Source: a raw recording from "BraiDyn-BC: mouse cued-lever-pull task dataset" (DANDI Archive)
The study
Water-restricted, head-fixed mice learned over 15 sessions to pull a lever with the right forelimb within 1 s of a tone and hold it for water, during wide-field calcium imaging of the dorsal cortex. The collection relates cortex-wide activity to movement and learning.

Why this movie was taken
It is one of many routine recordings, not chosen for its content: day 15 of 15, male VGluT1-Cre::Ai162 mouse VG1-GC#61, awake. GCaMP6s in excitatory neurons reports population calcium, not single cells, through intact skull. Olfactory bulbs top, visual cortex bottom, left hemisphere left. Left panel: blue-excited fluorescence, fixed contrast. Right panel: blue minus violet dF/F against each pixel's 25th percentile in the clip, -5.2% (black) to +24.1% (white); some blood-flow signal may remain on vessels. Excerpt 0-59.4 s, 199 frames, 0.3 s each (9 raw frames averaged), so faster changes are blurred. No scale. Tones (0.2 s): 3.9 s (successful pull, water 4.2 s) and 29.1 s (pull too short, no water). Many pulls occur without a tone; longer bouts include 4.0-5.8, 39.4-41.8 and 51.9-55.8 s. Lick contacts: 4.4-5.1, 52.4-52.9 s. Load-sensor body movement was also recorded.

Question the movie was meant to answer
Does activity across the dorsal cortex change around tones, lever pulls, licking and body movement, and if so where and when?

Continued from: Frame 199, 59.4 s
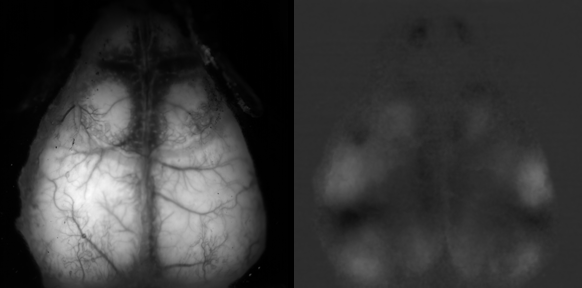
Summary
The dorsal cortex of this trained mouse keeps cycling through a few largely bilateral patterns, most of them outside cued trials. Each GCaMP6s signal pools calcium from many excitatory neurons, probably driven by thalamic, callosal and neuromodulatory input plus bodily feedback. Central, probably limb somatosensory, areas follow movement: they rise within about a second of most pulls, cued or not (5.4, 10.8, 13.8, 16.8, 20.7, 24.6, 30.0, 37.2, 45.9 s), peak at 54.3 s when body movement is greatest, and sink below reference when the mouse is still (2.4, 8.4, 27.0 s). Visual areas instead flare abruptly, with variable frontal partners, near 0.6, 15.9, 20.1, 25.5, 27.6, 36.0, 42.9, 49.5 and 51.9 s, some just before or at a pull and some with no pull nearby. Central areas are often spared during these flares and lead afterward when a pull occurs, but the order is not fixed: at 24.3 s they rise together, and at 25.5 s central cortex falls after the pull while visual cortex flares. Anterolateral frontal cortex flashes alone at 19.5, 21.3 and 22.5 s and is strong during licking at 52.8 s. The clip ends with paired lateral, possibly orofacial, activity (59.4 s).

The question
Yes for movement, only partly for the rest. Central limb cortex tracks body movement closely across 2 s intervals (correlation 0.82; visual 0.37, frontal 0.19), and correlates best with pulling about 0.6 s later. The central relation recurs in two other recordings of this mouse (0.83 and 0.89). Pulls themselves move the body, so limb feedback and general movement cannot be separated, and the effect is on both sides. A left bias appears around both cued pulls (3.9, 29.7 s).

A tone response cannot be isolated: frontal cortex was already rising at 3.6 s, before the first tone, and left visual cortex rose in the same 0.3 s sample as the second (29.1 s). Water and licking are not needed for the frontal-to-somatosensory sequence (29.7-31.8 s), though anterolateral cortex is strong around licking (4.8, 52.8 s). The midline sinus brightens within about half a second of some pulls (4.2, 29.4, 45.9, 48.0, 52.2 s), by over 40% in raw fluorescence at the strongest. Reduced blood there or brain motion is likely, as movement onset raises even calcium-insensitive fluorescence (PMC12119086), so the first moments of these responses are partly non-neuronal.

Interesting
1. Visual flares do not require movement: one at 27.6 s falls in near-complete stillness, and 0.6 s has no pull, while central cortex stays at or below reference. In another recording of this mouse many flares fall in quiet periods. They could reflect an internal state, eye or whisker movement, or visual input. I am fairly confident of the pattern, not its cause. Opposition is limited to such events, since visual and central signals correlate positively over the whole clip (0.40). Eye and face video, darkness and calcium-insensitive GFP controls would test it.

2. The olfactory bulbs trail central cortex by about 0.6-0.9 s (correlation 0.65) and often outlast it (7.2, 17.1, 32.1 s), but not always follow it (25.8, 50.4 s). Sniffing that accompanies movement or a slow vascular response could explain this. The lag is clear but its neuronal origin is uncertain; recording respiration and separate violet-channel signals would help.

3. Some visual events start unevenly: a left focus precedes bilateral activation at 15.6 s, just before a right-forelimb pull, and left posterolateral cortex leads at 3.6-3.9 s. Callosal recruitment, uneven thalamic drive or preparation is possible. Confidence is low to moderate; faster imaging, many trials and callosal silencing could distinguish these.

